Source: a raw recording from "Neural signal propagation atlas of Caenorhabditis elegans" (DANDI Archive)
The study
The authors activate single head neurons of C. elegans, one at a time, while imaging calcium across the head, to map how activity passes between neurons and compare this with the anatomical wiring.

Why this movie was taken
It is a 59 s excerpt from one of 113 wild-type-background recordings, not chosen for what it shows. An immobilized, awake L4 larva (strain AML462) expresses nuclear GCaMP6s (brighter when calcium rises) and the light-activated actuator GUR-3/PRDX-2 throughout its neurons. Small spots are neuronal nuclei; much larger blobs are probably not neurons. Left: fluorescence. Right: change relative to the first 7 s, orange up, blue down, saturating at ±99%, each frame averaged with the one before; movement gives paired orange and blue edges. Two-photon pulses were aimed at ASGL (7.6–8.1 s; ring 27% from left, 61% from top of each panel) and CEPVL (38.3–38.8 s; 36%, 36%). The ring appears 3 s before each pulse and is red during it; a flash only during a pulse can be artefact. Each frame is a maximum projection of about 25 planes, 2 volumes/s, so depth is lost. No motion or bleaching correction; scale not recorded; view may be rotated or mirrored.

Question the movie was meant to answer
Does calcium change in the targeted neuron or in other neurons around each pulse, and if so when, where and in which direction?

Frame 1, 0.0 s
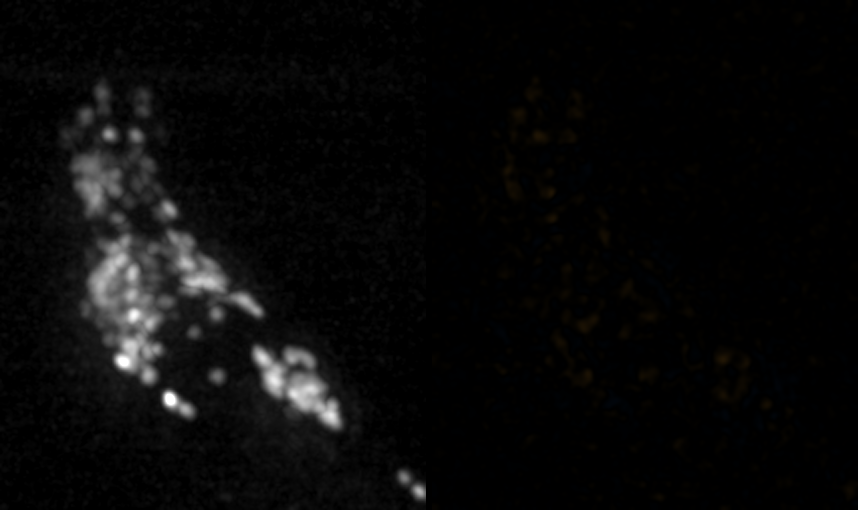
The neurons filmed here form most of the worm's brain: ganglia packed around the nerve ring, where their processes exchange signals through chemical synapses, gap junctions and extrasynaptic messengers such as neuropeptides. Taking the published positions of the two targets as a guide, the nose is probably toward the sparse nuclei at the narrow end. The dark-cored gap behind the anterior ganglion then probably holds the nerve ring, since neuropil carries little nuclear label. Behind it lie the lateral and ventral ganglia, and the separate posterior cluster may be the retrovesicular ganglion, leading to the ventral cord.

GUR-3 with PRDX-2 makes a neuron light-sensitive, so a focused two-photon pulse should depolarize it and raise its calcium. The experiment will drive ASGL, an amphid chemosensory neuron, then CEPVL, a dopaminergic mechanosensory neuron, and ask which partners follow. Nuclear GCaMP6s reports that calcium slowly, smoothing over fast electrical events.

No pulse has yet been given, and the network sits near its baseline: nuclei show only faint, scattered differences from their 7 s average, mostly slightly positive, with no neuron or ganglion standing out. The very bright nuclei need not be the most active, because brightness also depends on expression and on overlap in the projection.

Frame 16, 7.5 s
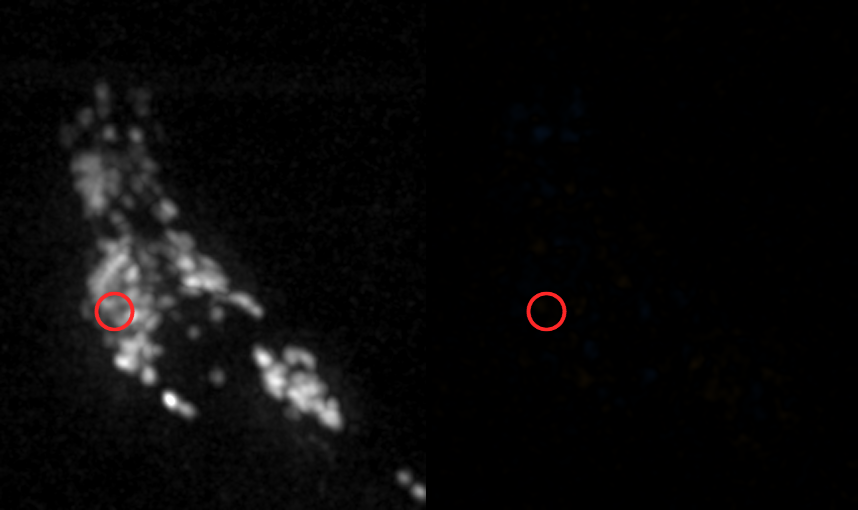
The network is nearly at rest up to the first pulse. From 0 to 7.5 s no neuron makes a calcium rise that lasts, and the weak positive differences seen at the start are gone by 2.5 s. This quiet stretch is the baseline for judging ASGL's effects, although the comparison reference comes from nearly the same seconds, so it would hide steady activity.

The pulse is only now arriving, and ASGL's position in the lateral ganglion shows no clear rise yet. That is expected: light has to act through GUR-3 and PRDX-2, probably by way of hydrogen peroxide, before the cell depolarizes, and calcium must then build up in the nucleus.

Several nuclei near the nose have dipped together since about 6 s, more than a second before the light, so ASGL cannot have inhibited them. A slight shift of the nose is likelier. One of them has been losing brightness slowly and unevenly through the baseline itself, so its reading is already unreliable as a response to the pulse.

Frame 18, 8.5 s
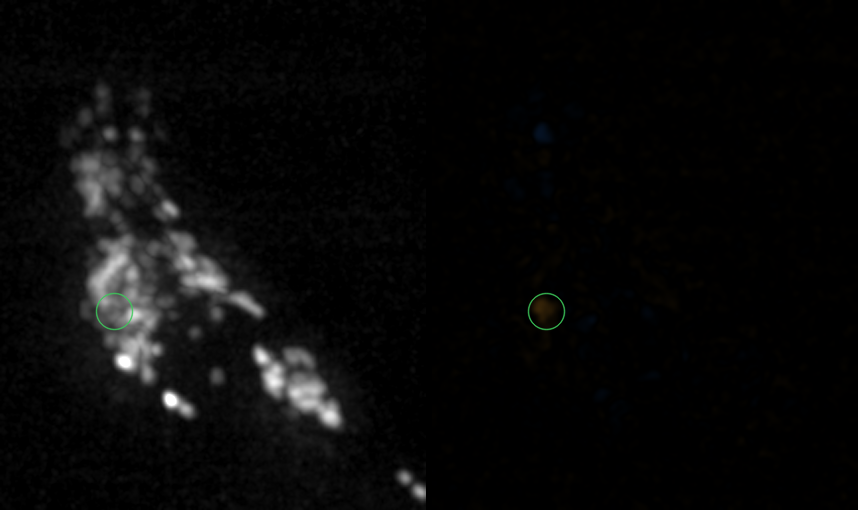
ASGL has not yet answered the pulse. A brightening confined to its position in the lateral ganglion appears at 8.0 s, during the light, but by 8.5 s the fluorescence there is back at baseline; the weak change signal still showing is the flash carried over by averaging. Light exciting the indicator directly explains a signal that comes and goes within one sweep of the volume, and targets in other worms of this dataset flash and fall in the same way. If GUR-3/PRDX-2 has begun to act, its effect on nuclear calcium is not yet visible.

No other neuron shows a clear rise, so spread from ASGL is not evident. One nucleus near the nose stays below baseline and has dipped further while its neighbours partly recover, so the shared shift explains this cell less well. Its calcium may be falling, but its decline was under way before the light, giving no reason to credit ASGL, and a slight change in depth remains possible.

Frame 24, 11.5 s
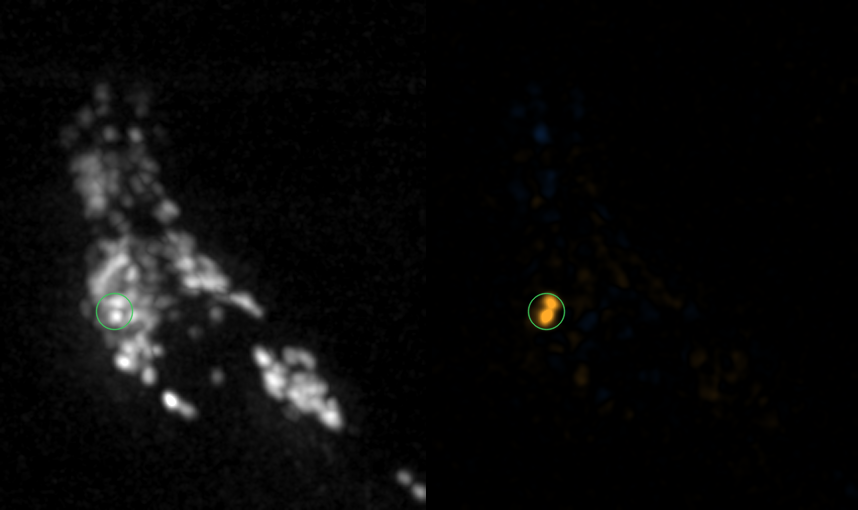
The pulse has triggered a strong, slightly delayed calcium rise at ASGL's position. The flash was over by 8.5 s; a new rise is already present at 9.0 s, within a second of the pulse ending, and climbs steeply in the dark until by 11.5 s both nuclei there are about 2.7 to 2.9 times as bright as before. Such continued growth fits GUR-3/PRDX-2 signalling, calcium entry and nuclear calcium build-up, though their shares cannot be separated here.

Two touching nuclei brighten, the one farther from the nose leading in strength. One is probably ASGL, but which is unclear. The other may have been caught by the same light or driven by ASGL through a synapse or gap junction; their shared onset favours neither securely.

Wider spread is not convincing. A dim nucleus farther toward the midline is slightly raised from about 10.5 s, still close to its own fluctuation. The other faint, mixed changes at 11.5 s look like slight movement, while the dimmed nucleus near the nose keeps falling slowly, as it did before the pulse.

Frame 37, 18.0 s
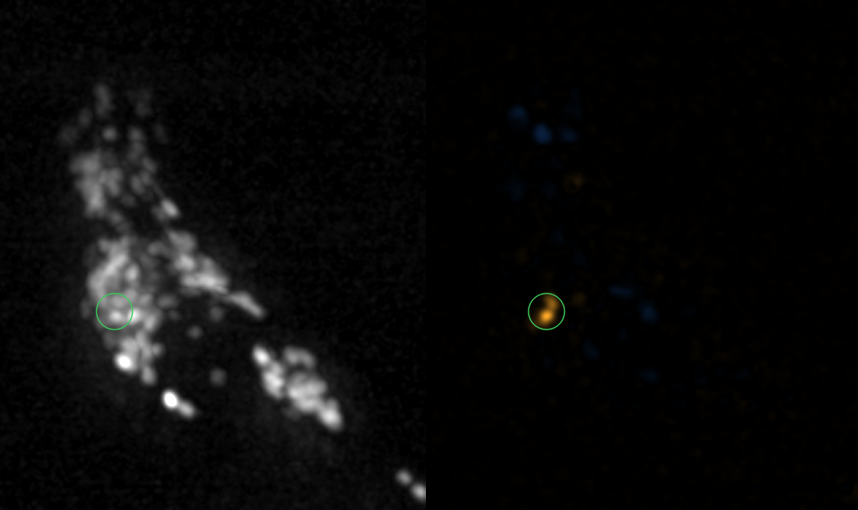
Calcium at ASGL's position is now recovering. The two touching nuclei stay near their maximum until about 13 s, then decline gradually, yet both remain well above baseline at 18.0 s, ten seconds after the pulse. The rise took two to three seconds, so recovery is much slower. Probably the GUR-3/PRDX-2 drive is fading while pumps and exchangers clear calcium, with nuclear buffering and slow GCaMP6s unbinding prolonging the signal. The nucleus nearer the nose fades further, which fits weaker or briefer activation but does not show which cell is ASGL.

One other neuron may have followed. A dim nucleus toward the midline and somewhat nearer the nose than the pair rises with it, peaks at about a third above baseline at 12 to 13.5 s and is fading by 18.0 s. Closer nuclei do not share the rise, so stray glow is unlikely; a downstream partner is possible, but one small response cannot prove it. A different neuron, beside the pair toward the midline, only begins to rise at about 17 s.

The dimmed nucleus near the nose keeps falling, to about half its starting brightness, and a neighbour has begun to fall since about 15 s; an isolated nucleus behind the nerve ring has lost about a third. Falling calcium is possible, but bleaching or a depth shift could look the same.

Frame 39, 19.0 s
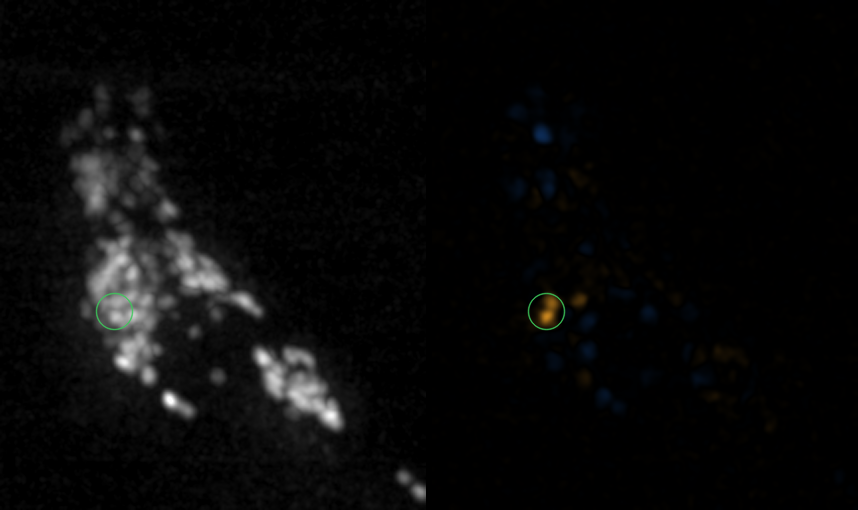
The head has probably shifted slightly, most likely in depth, as an awake, immobilized worm's muscles can still cause. Between 18.5 and 19.0 s, small rises and falls appear side by side from the anterior ganglion to the posterior cluster, and several bright nuclei behind ASGL dim together. Changes of mixed sign, arriving within about half a second in separate ganglia some 11 s after the pulse, fit slight tissue movement better than a calcium signal spreading from ASGL, though real activity in some cells could be hidden among them.

Calcium at ASGL's position remains raised and continues its slow decline; small differences between the two nuclei over these sweeps are within their scatter. The neuron beside the pair, toward the midline, is now clearly brighter, by roughly half. It had begun to rise at about 17 s, before this shift, so movement need not be the whole cause; starting some 9 s after the pulse, it could be a late partner of ASGL or active on its own. The dimmed nucleus near the nose stays low.

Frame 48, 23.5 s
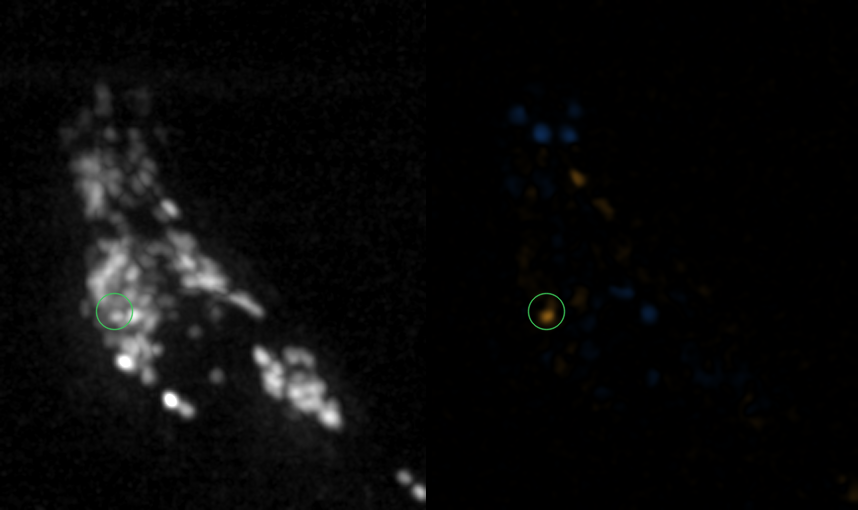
Calcium at ASGL's position keeps recovering, unevenly. The nucleus nearer the nose is well on its way to baseline by 23.5 s while its partner stays about 80% above it, so the two differ in recovery; weaker activation or faster clearance could explain it. The neuron beside the pair, toward the midline, flickers strongly from sweep to sweep but on average stays about a third brighter than before, so its rise was not just a momentary displacement. The dim nucleus that brightened with ASGL is back at baseline.

A slower change runs through the anterior ganglion and nose. One neuron along the edge of the anterior ganglion has climbed steadily since about 15 s and is now raised by some 70 to 80%, and a second behind it rises weakly from about 21.5 s, neither with paired dark edges. Over the same seconds two nuclei near the nose have fallen to about half or less. This could be spontaneous activity, with some cells rising as others fall. A gradual ramp with no step near the pulse is hard to credit to ASGL, and a slight tilt of the nose in depth could mimic part of it.

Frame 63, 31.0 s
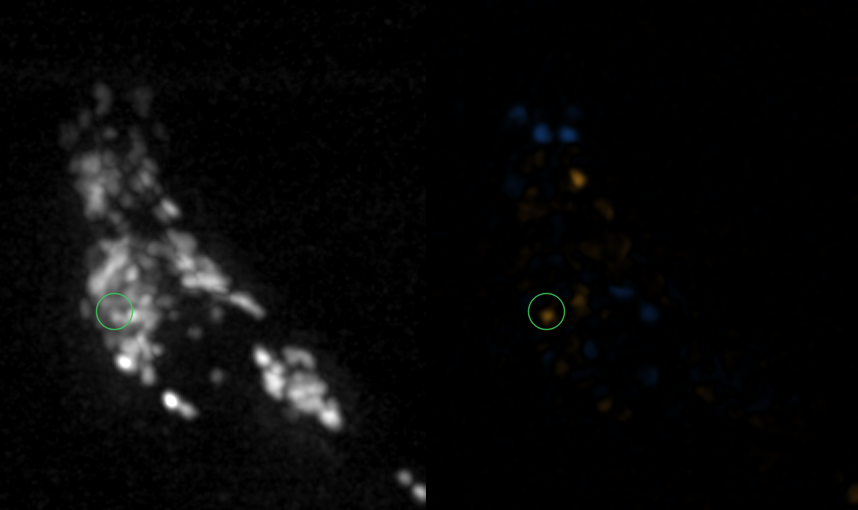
ASGL's response is in its slow tail. The nucleus farther from the nose is the only one of the touching pair still clearly raised; it changes little until about 28.5 s and is somewhat weaker by 31.0 s, some 23 s after the pulse, when it is still about 60% above baseline. Its partner has come back close to baseline, supporting a real difference in recovery. Residual GUR-3/PRDX-2 drive or slow calcium clearance could sustain the tail; fluorescence alone cannot separate them.

No new response spreads from ASGL. The neuron toward the midline remains modestly raised, so a sustained downstream effect is possible but unproven.

In the anterior ganglion, the neuron that has been climbing since about 15 s now levels off at nearly twice its starting brightness, with fluctuations, consistent with spontaneous activity; the second fades by 24 s and returns only weakly. Of the low nuclei near the nose, one has nearly levelled off while the other keeps falling, to about a third of its starting brightness; a few isolated ones behind the nerve ring stay nearly constant. Most nuclei across the head keep their brightness, so general bleaching does not explain the falls. Depth or calcium could, and these offsets should be discounted when judging CEPVL's pulse.

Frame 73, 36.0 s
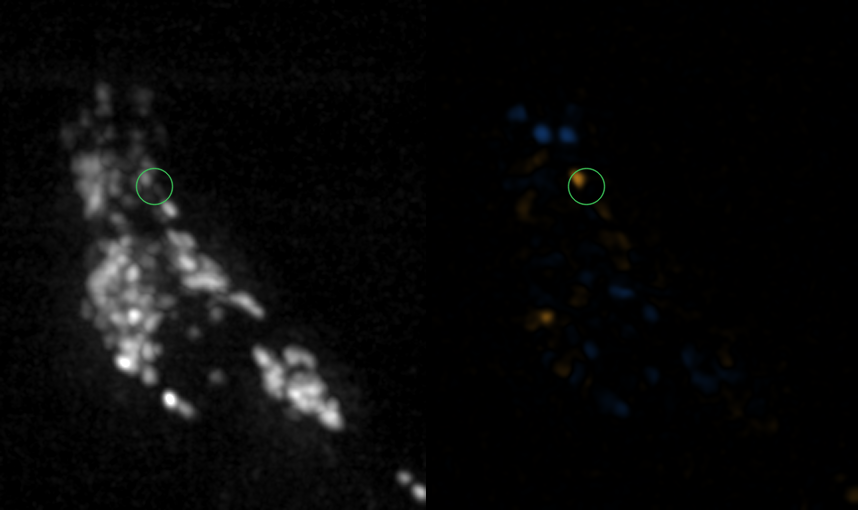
CEPVL's site is not at rest as its pulse approaches. The anterior-ganglion neuron that has been rising since about 15 s lies at the edge of the target; it weakens from about 33.5 to 35.0 s, then strengthens again by 36.0 s to about twice its starting brightness. No light has yet been aimed there, so it could be CEPVL or a close neighbour with ongoing activity. Any later response must exceed this fluctuating level.

The nucleus at ASGL's position stays raised, with no clear further decline from 31.0 s, and looks slightly stronger at 36.0 s. The tail may be a very slow recovery, but the head probably shifts slightly at this moment: the lateral ganglion changes appearance, and small mixed rises and falls appear from the anterior ganglion to the posterior cluster. The late strengthening at both sites could therefore be partly movement.

The neuron toward the midline still averages about a third above baseline, though it drops close to baseline in single sweeps. The dim nuclei near the nose stay low.

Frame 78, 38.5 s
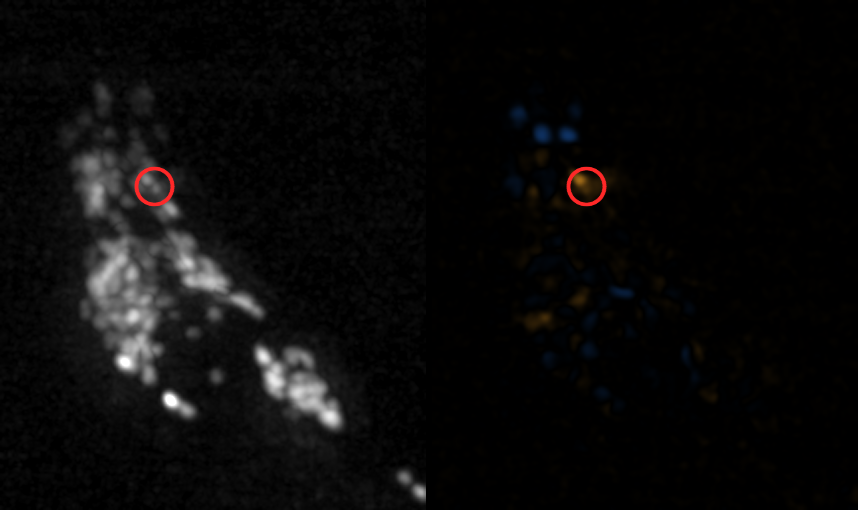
CEPVL's pulse is just arriving, and no calcium response to it can be claimed yet. A diffuse brightening fills the target at 38.5 s and spills into tissue outside the head's labelled nuclei. Something that sudden and broad, during the light, is more likely excitation by the pulse itself than calcium entry; at ASGL's site too, the flash came first and the lasting rise only after the light was off.

The flash also makes a faint second nucleus easier to see near the target's centre, so the spontaneously active neuron at the edge may be a neighbour rather than CEPVL. That neuron dipped at about 37.0 to 37.5 s, so CEPVL's pulse meets a fluctuating, still raised background.

The nucleus at ASGL's position weakens again, suggesting its strengthening at 36.0 s was transient or movement. The neuron toward the midline stays modestly raised, as it was well before this pulse, so CEPVL cannot explain it. The nuclei near the nose stay low, and small mixed changes elsewhere look like slight movement.

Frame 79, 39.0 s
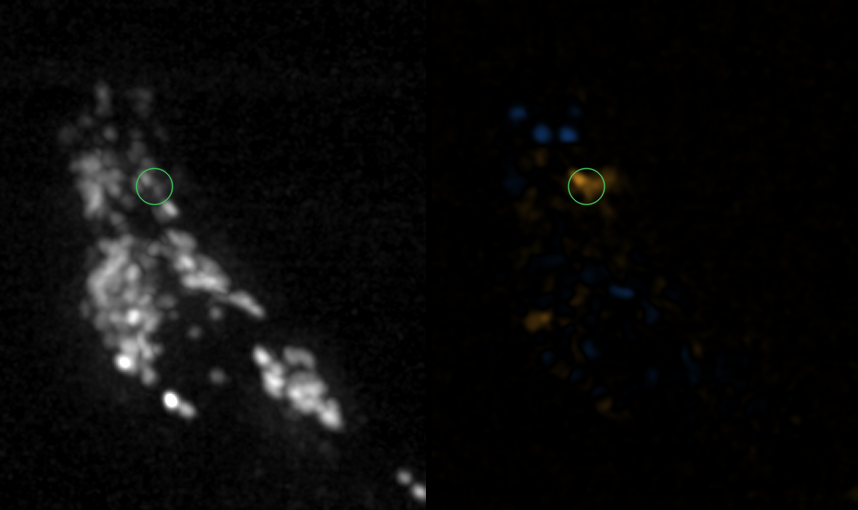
CEPVL's response still cannot be separated from its pulse, which ended about 0.2 s ago. The change signal at the target is stronger and wider at 39.0 s, but it averages two sweeps that both contain the flash, and it still spreads over the nucleus at the edge, the site's centre and tissue outside the labelled nuclei. Calcium entering one neuron should stay within its nucleus here, so much of this is probably light from the pulse. In the fluorescence, the faint central nucleus is already somewhat dimmer than during the pulse. If GUR-3/PRDX-2 acts as quickly here as at ASGL's site, a true rise would be expected by about 40 s.

No other neuron shows a convincing response. ASGL's position stays raised, and the neuron toward the midline remains modestly raised within its usual flicker. The low nuclei near the nose are unchanged, so the pulse has not visibly altered them.

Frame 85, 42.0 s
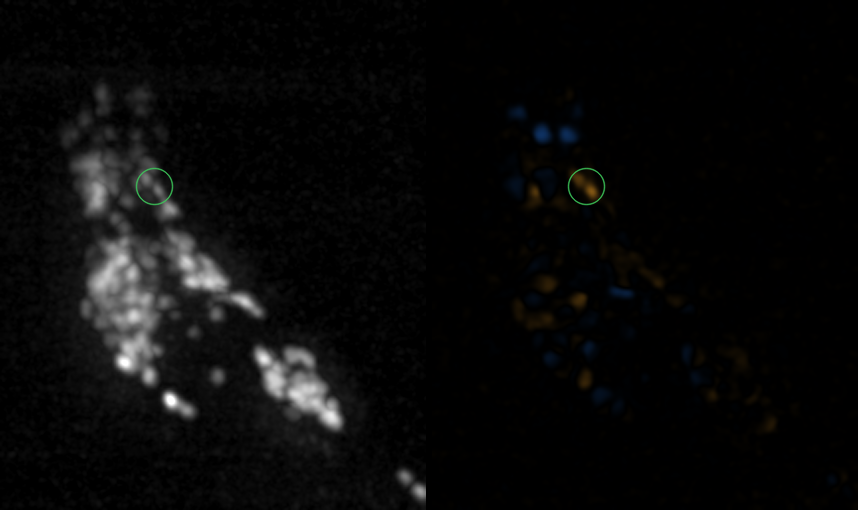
CEPVL, or a neuron overlapping its target, is now starting a delayed response. The broad brightening was gone by 40.0 s, confirming that it was largely light from the pulse, and only the already active neuron at the edge stayed raised. A compact second signal then appears near the target's centre, faintly at 41.0 s and clearly at 41.5 s, and by 42.0 s it is bright enough to rival that neighbour. Nothing rose at the centre around 40 s, as ASGL's timing would have predicted; a weaker GUR-3/PRDX-2 drive, or slower calcium build-up, could explain an onset more than two seconds after the pulse.

The timing demands caution, because small mixed changes spread from the anterior ganglion to the posterior cluster at 42.0 s, most likely a slight head shift. That shift could bring a brighter nucleus into the centre, but the rise had begun a second earlier. The neighbour's dip at 41.5 s lasts one sweep, ASGL's site is simply continuing its decline, and the neuron toward the midline is within its usual flicker, so none of these is evidence of spread. Persistence at the centre would favour calcium.

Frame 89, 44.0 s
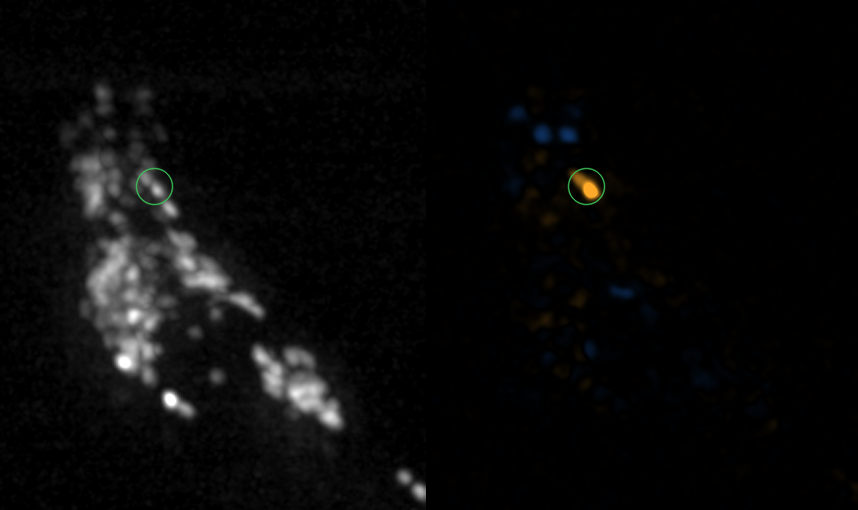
The nucleus near CEPVL's target centre is undergoing a strong calcium rise, most likely CEPVL's own delayed response. It climbs steeply after 42.5 s, passes the change display's limit by about 43.5 s and is several times its starting brightness at 44.0 s, a distinct bright nucleus in the fluorescence. The small mixed changes elsewhere come and go without growing, so a head shift cannot explain this sustained growth. Onset more than two seconds after the pulse is slower than at ASGL's site, yet the climb again takes two to three seconds. Perhaps CEPVL needed longer for GUR-3/PRDX-2 to bring it to the point where calcium channels open strongly.

The spontaneously active neighbour nearer the nose strengthens only modestly; stray light, coupling to CEPVL or blur from the brighter nucleus could each explain that. No distant neuron follows. ASGL's site is close to baseline, the neuron toward the midline keeps its modest, flickering elevation, and the low nuclei near the nose stay unchanged.

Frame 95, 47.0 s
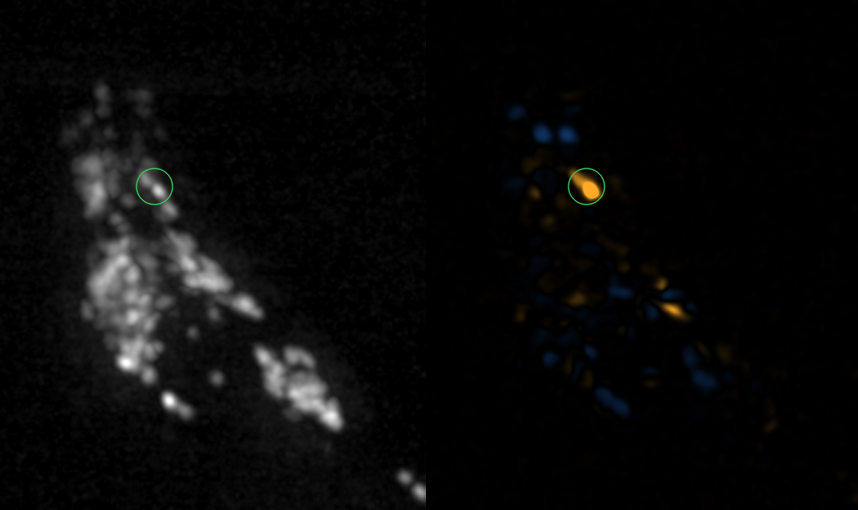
CEPVL's presumed calcium response has reached a plateau: the central nucleus is brightest at about 45 s and is still several times its baseline at 47.0 s, over eight seconds after its pulse. ASGL's site was already declining about five seconds after its pulse, so this later response also peaks later. Calcium entry probably still balances clearance. The active neighbour nearer the nose, raised long before the pulse, steps up to a new level at about 45 s. That follows CEPVL's rise by a few seconds, so coupling is possible, but blur from the bright nucleus or the neighbour's own activity could contribute. ASGL's site has returned to baseline.

A new rise appears at 46.5 s and strengthens at 47.0 s in a nucleus at the rear end of the nuclear file opposite the lateral ganglion, probably in the ventral ganglion. Its delay could allow recruitment through CEPVL, but dark edges flank it, its outline changes, and bright nuclei behind the lateral ganglion dim together. Local movement is therefore likelier, unless the rise outlasts the shift. The low nuclei near the nose are unchanged.

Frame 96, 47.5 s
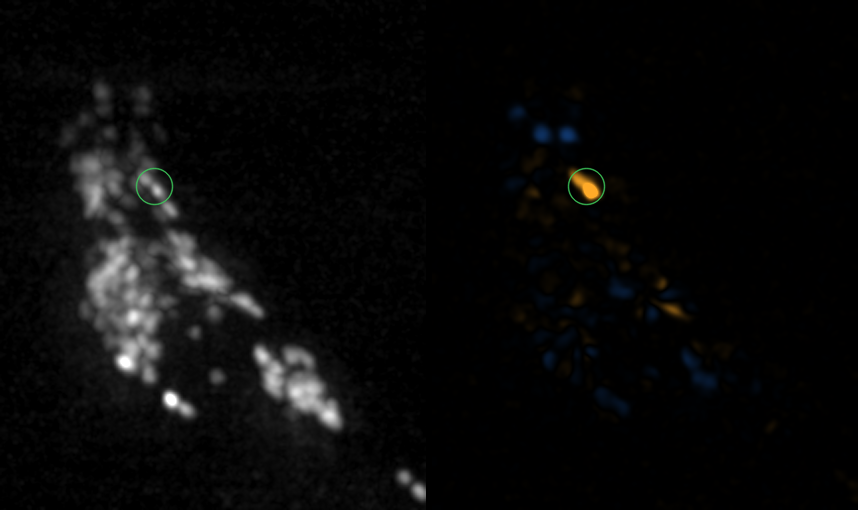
The head is settling after its shift, and CEPVL's presumed response continues through it. The central nucleus and its neighbour nearer the nose both stay strongly raised at 47.5 s, just over nine seconds after the pulse. In the fluorescence the central nucleus looks somewhat dimmer than at 47.0 s. Its calcium may be starting to fall, but the shift could also have dimmed it, and display saturation plus averaging would hide an early decline.

The ventral-ganglion rise is already nearly over in the fluorescence as the nucleus returns to its place; most of what remains in the change signal is carried over from the sweep before. A signal that lasts only two sweeps and vanishes with the displacement points to movement rather than recruitment by CEPVL. At the rear of the lateral ganglion, several nuclei brighten in the fluorescence while the change signal breaks into fine, alternating rises and falls. Such a pattern fits tissue displacement, probably including depth, better than coordinated calcium entry. ASGL's site stays at baseline, the neuron toward the midline keeps its earlier elevation, and the low nuclei near the nose are unchanged.

